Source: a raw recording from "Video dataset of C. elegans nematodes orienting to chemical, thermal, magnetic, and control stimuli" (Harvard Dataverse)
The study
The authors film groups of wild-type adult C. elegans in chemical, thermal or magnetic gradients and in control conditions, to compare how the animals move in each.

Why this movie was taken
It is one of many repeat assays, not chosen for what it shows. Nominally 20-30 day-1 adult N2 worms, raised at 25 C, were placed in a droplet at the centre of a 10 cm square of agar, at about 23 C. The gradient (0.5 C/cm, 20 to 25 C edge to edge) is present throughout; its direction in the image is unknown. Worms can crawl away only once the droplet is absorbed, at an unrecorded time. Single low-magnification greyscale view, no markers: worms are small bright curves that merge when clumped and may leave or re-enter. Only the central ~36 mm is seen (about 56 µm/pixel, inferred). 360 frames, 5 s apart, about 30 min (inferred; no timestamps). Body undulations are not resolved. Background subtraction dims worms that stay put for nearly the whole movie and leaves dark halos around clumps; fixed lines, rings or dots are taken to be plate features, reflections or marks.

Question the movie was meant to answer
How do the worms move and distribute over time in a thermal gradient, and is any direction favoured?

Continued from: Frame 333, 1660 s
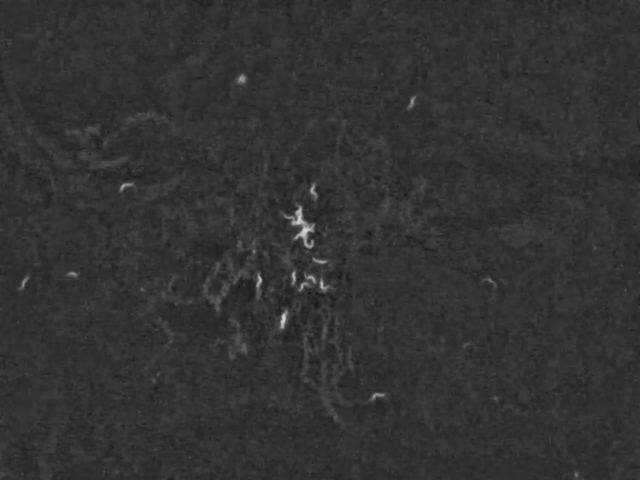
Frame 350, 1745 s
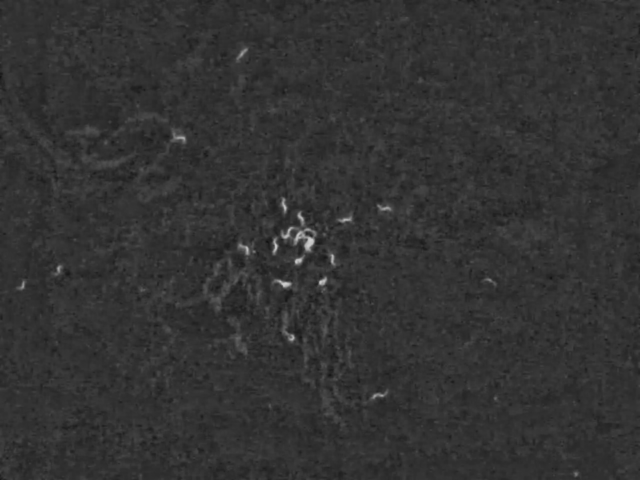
The group loosens further without dispersing. The core draws together around 1690-1700 s, then stretches and opens, and by 1745 s it is a few arched bodies beside one thick, unresolved knot. About seventeen worms are now separate, against fifteen, most within roughly 4 mm. The thick body below was indeed a pair: it forks at 1675 s and parts by 1690 s, again showing that contact is reversible.

Local search still limits spread. Several worms near the core are compact or hooked at 1745 s, probably in sharp turns. One below goes out about 2 mm, curls into a ring at 1695 s, and then apparently runs back past the core's lower edge, some 5.5 mm by 1745 s. Above, one worm runs about 5 mm inward at roughly 0.14 mm/s, then stalls from 1715 s, well short of the group, so it was not simply drawn in. Its neighbour approaches until 1700 s, then turns and runs nearly 4 mm outward.

On the favoured side, one worm travels about 4 mm, coils near 1730 s and straightens, probably an omega turn; the more distant worms hardly travel, and the worm farthest below holds one posture in place. No shared thermal heading emerges.

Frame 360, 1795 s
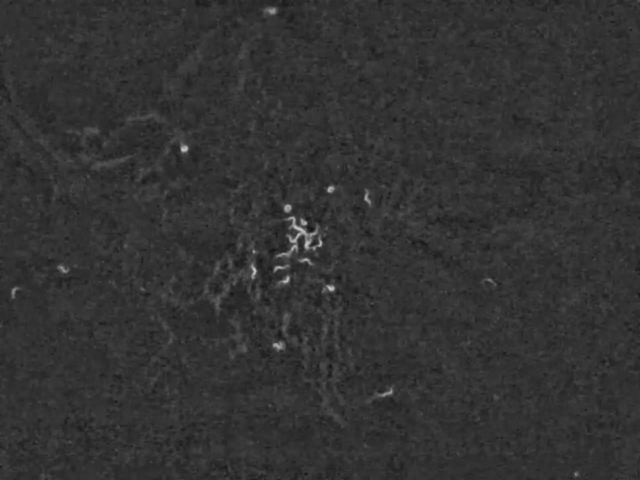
The group ends the recording loosely gathered rather than dispersed. The thick knot seen at 1745 s opens into radiating bodies by 1760 s, partly closes by 1780 s, then stretches into a thin, branched chain by 1795 s. About sixteen worms are separate, and most stay within 5 mm of it, so contacts still form and fail after nearly 30 minutes.

Turning now outweighs travel. The longest clear run is above, about 2.6 mm outward at 0.1 mm/s until 1770 s; that worm then stalls just inside the edge of view. The worm that had stalled farther down curls and straightens repeatedly almost in place. From 1770 s about two in five of the separate worms are compact at once, against about one in six in the interval before; one above the chain stays curled for about 25 s, long for a single omega turn. A share almost as high was reached around 1500 s, so chance overlap of individual turns is enough to explain it, although a shared disturbance cannot be excluded.

The far worms lie on several sides and most hardly move. The visible distribution therefore reflects local search and continuing contact, with no demonstrable thermal preference.

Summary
The system is a group of young adult *C. elegans*, each crawling by body-wall muscle waves and resetting its course with reversals and sharp turns. From other work, AFD thermosensory neurons can bias this turning and steering. Here, contact within the group, individual search and long pauses dominated. About seven worms or pairs were outside the clump at 0 s, and most rejoined it by 95 s. The clump then repeatedly opened and closed, leaving three clearly separate worms in view at 445 s, about eight at 670 s and five at 895 s. Between 1285 and 1315 s it stretched into a chain and separate worms rose from about ten to fifteen, reaching about twenty by 1465 s. Contacts kept re-forming, with about thirteen separate at 1605 s and sixteen at 1795 s. Free worms ran at roughly 0.1-0.18 mm/s, then often turned, lingered or returned; several held one place for 100 s or more. Residual liquid, entanglement or neighbours' cues could explain the cohesion; the movie cannot separate them.

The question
The movie answers this partly. It shows how the worms move: runs broken by reorientation and pauses, with slow, reversible spread from a persistent group (0, 445, 1315, 1465 and 1795 s). It does not establish a favoured direction. About 2-3 distant worms lay mostly on one side from the start, and about five of six or seven did so around 1260-1440 s; the visible worm area then lay about 2 mm toward that side, but only about 1 mm by the end. Most of those worms barely travelled, some ran back inward (1445, 1605 and 1660 s), and runs elsewhere opposed each other. One no-gradient control also spread unevenly, by 1-3 mm toward one side in its second half, so an imbalance this size needs no thermal cue. The gradient's direction is unknown, worms can leave view, and clumped worms are uncounted, so a weak thermal bias could be missed. Many repeats with known gradient direction are needed.

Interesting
First, the group re-forms after loosening (1115-1200 s and 1415-1465 s). Some isolated pairs touch and part within seconds, but a leaver stayed joined to a still worm beside the clump from 1040 to about 1225 s. Clumps also persisted in two other gradient runs and in both no-stimulus controls examined, one of them until about 1300 s, so the gradient is not needed for them. Cohesion may need liquid, crowding, sluggish partners or local cues. I am confident of the cycling, but not of its cause. Varying agar dryness and worm number, and testing *daf-22* worms, which lack the indole ascarosides that attract hermaphrodites (PMC3254649), would help separate these.

Second, about two in five separate worms are compact from about 1770 s, against one in six before 1740 s, but a share almost as high occurred around 1500 s. Chance overlap of turns is therefore the simpler reading; a shared disturbance is possible. I am fairly sure of the postures, much less of any synchrony. Higher-resolution filming with vibration and light logged, then comparing repeats, would test it.

Third, stillness is common. One worm held a single posture below the clump from about 170 to 270 s, another lay coiled from about 500 to 640 s, and a third stayed beside the clump from 480 to about 1235 s; the first and third moved again after others touched them. One outlier stops curling by about 690 s and hardly moves for the remaining 18 minutes; it may be quiescent, injured or dead. The stillness is fairly certain, the state unknown. Touching such worms, or imaging pharyngeal pumping and posture, would distinguish these.

